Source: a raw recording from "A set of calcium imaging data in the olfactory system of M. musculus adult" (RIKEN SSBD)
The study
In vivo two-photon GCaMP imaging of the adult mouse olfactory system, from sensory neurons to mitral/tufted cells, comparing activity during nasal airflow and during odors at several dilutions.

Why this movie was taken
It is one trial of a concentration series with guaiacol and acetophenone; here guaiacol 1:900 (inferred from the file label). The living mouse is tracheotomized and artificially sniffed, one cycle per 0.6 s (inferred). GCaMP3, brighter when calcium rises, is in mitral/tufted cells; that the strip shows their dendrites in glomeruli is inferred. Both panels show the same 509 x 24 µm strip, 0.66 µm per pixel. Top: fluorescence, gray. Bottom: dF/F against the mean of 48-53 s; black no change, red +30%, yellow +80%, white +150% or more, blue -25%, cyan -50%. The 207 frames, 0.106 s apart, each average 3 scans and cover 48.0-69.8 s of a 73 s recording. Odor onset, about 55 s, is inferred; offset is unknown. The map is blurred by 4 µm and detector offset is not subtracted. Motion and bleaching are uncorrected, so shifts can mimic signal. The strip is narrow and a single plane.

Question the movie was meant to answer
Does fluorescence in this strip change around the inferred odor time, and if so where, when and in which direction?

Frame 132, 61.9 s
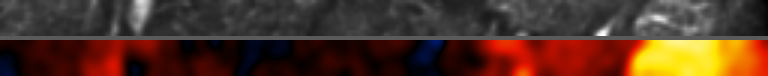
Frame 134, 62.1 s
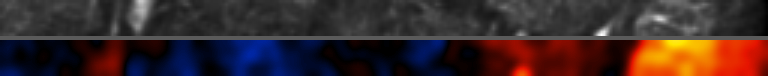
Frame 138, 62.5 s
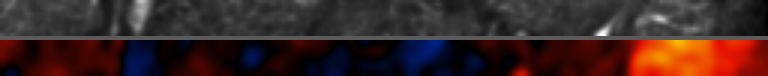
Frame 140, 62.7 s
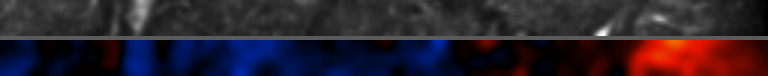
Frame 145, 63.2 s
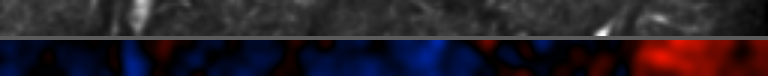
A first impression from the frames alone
The after-effect tends to have the opposite sign to the odor response, territory by territory. Seen: neuropil beside the thick profile was held below baseline with a damped sniff swing during odor, and afterwards swings above its pre-odor size. Far-end neuropil was also damped and briefly overshoots. Mid-strip neuropil was weakly excited (about 25-40%) and ends about 4-11% low with little sniff response. The second glomerulus was strongly excited and ends slightly low with about half its airflow swing. The first glomerulus returns close to baseline, and the thick profile later rises again, so the rule is not perfect. Inference: the network may reset its gain after odor, turning down glomeruli that were driven and turning up those that were suppressed. Adaptation in sensory neurons could explain the first group but not the enhanced second group, which suggests a circuit component such as changing presynaptic or periglomerular inhibition. The result would be a negative afterimage of the odor map written on the airflow rhythm. The notes describe the parts but do not test them as one rule.

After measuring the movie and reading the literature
Olfactory bulb regions partly invert after an odor
In all five trials from one mouse, one olfactory-bulb region that an odor had quieted stays brighter, with larger sniff-locked swings, for about eight seconds after the odor, while three excited regions stay dimmer with smaller swings; four other excited structures do not follow this pattern consistently, so it is a tendency and not a rule.

The tests that would decide the claim are missing: no blank trials, no odor with a clearly different map, no sensory terminals. Two tests that could be run went against a graded rule. Within a tile, stronger odor responses do not bring stronger opposite after-effects (+0.18), and the tile profile of swing change does not beat shifted profiles (rank 0.17).

What is seen is nevertheless solid for four territories. Beside the thick profile, neuropil held 12% below baseline ends 14% above it and swings 1.28 times as much. Two mid-strip regions and the second glomerulus, excited by odor, end 3-9% low with about half their swing. All four repeat in five of five trials, over two odors and a 27-fold dilution range. Their 20 offsets exceed the spread within their baselines, the mid-strip one narrowly, and last to the end of the excerpt, about 8 s after the signal falls.

The swing needs care. In the reduced territories it falls more than brightness does, in 15 of 15. In the enhanced one much of the rise is the brighter baseline: after dividing by it, 1.12 remains in guaiacol trials and 1.25-1.37 in acetophenone, against sham values of 0.93-1.08.

Suppressed tiles end high in 49 of 54, but excited tiles end low in only 112 of 171 (15 of 33 in the main trial). The first glomerulus and thin profile are driven hard and show little. The thick profile is excited and later bright again in five of five, partly perhaps from a small shift. Far-end overshoot stays inside baseline spread in the main trial. The largest rebound follows the weakest suppression and starts during the odor. A fixed slow state of each territory fits nearly as well as a negative image.

Averaging acts equally before and after; motion is small; opposite changes exclude a single gain. Offset and gamma may alter sizes. Out-of-focus mixing in one plane remains possible.

Mechanism is untested. Adaptation could lower driven regions; a raised one suggests released inhibition, but residual dilute odor could also do it.

The nearest paper opened, PMC13066794, already reports inverted, lasting post-odor patterns in mitral/tufted glomerular dendrites of awake mice. What may be new is the two-way change in airflow-locked swing under imposed sniffing, which I did not find in passages read. The likely source paper, Iwata et al. 2017 (inferred; cited), was not available. Blank trials come first.

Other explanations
1. Fixed territory-specific slow state triggered by either odor, not set by response sign: about 40%. For: same profile for two odors and a 27-fold dilution range, no within-tile scaling, thick profile excited then high in 5 of 5. Against: suppressed tiles end high in 49/54. Not separable here.
2. Residual low-concentration odor exciting the beside-neuropil: about 15%. For: sniff-locked, peaks rise while troughs stay near or above baseline. Against: still suppressed at 1:8100; does not explain lowered mid-strip. Needs blanks or lower doses.
3. Sensory adaptation plus passive recovery as the whole story: about 15%. Fits the reduced regions; the enhanced one would need sensory neurons to be inhibited and rebound. Not tested.
4. Change of airflow at the valve: under 10%. No flow record. Would have to act oppositely by territory.
5. Slow spontaneous drift: under 10%. Four core territories leave their baseline spread in 20 of 20, but the baseline is only 6.4 s and there is no blank.
6. Motion, focus, bleaching: about 5% for neuropil; a likely contributor to the thick profile, where an edge doublet and a -0.54 px shift are seen.

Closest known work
PMC13066794 (opened: passages and two long sections) is nearest. Mitral/tufted dendrites in glomeruli of awake Thy1-GCaMP6f mice, acetophenone among the odors; ON and OFF patterns anticorrelated (median angle 124 degrees), called an inverted odor afterimage, odor information lasting 10 s or more, release of inhibition suggested. Same: opposite-signed after-state by glomerulus. Differs: awake, fixed concentrations (concentration scaling left open), many glomeruli; the passages read do not measure sniff-locked swing before and after odor. Left as possibly new: the change in swing under imposed sniffing.
PMC8059884 (opened, passages): glutamate input and calcium in the same glomeruli match, including suppression, with little evidence for mitral/tufted suppression by lateral inhibition; counts against a purely postsynaptic account.
PMC7378796 (opened, passages): sniff-locking of sensory and output neurons; no post-odor change in passages read.
PMC4672005 (opened, passages): adaptation across sniffs during odor. PMC8474650 (opened): search for post-odor terms gave no match.
PMC4585128 (not opened, abstract): prolonged odor reduces later glomerular responses, with reduced peripheral input.
PMC5457525 (not opened, abstract): distinct ON and OFF ensembles in an insect.
Patterson et al. 2013 PNAS (not opened; title in the reference list): odor afterimage in the bulb.

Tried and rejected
Sham baseline halves: swing ratios 0.80-1.39 over seven territories. First glomerulus and thin profile have almost no pre-odor swing, so their ratios are not used. One bootstrap in the core set touches no change: second glomerulus, Acp2700, 0.58-1.00. Pre-odor swing as predictor: rho 0.09-0.38; drift during odor: 0.02-0.75, inconsistent. Image edge (x>720) set aside: 2-4% of pixels clip to black. Thick profile swing rise vanishes after dividing by its mean (0.95-1.11).
Could processing make it? Three-scan averaging damps the 1.66 Hz swing equally before and after; gamma and 8-bit display can alter percentages; unsubtracted offset alters sizes but not signs; 4 um blur affects only the map panel, not the gray-panel measures. Single plane: out-of-focus light can mix neighbours. The excerpt stops at 69.8 s, so recovery is not seen. Tiles are not independent: about eight to ten territories, one mouse. A check failed; a check was refused.

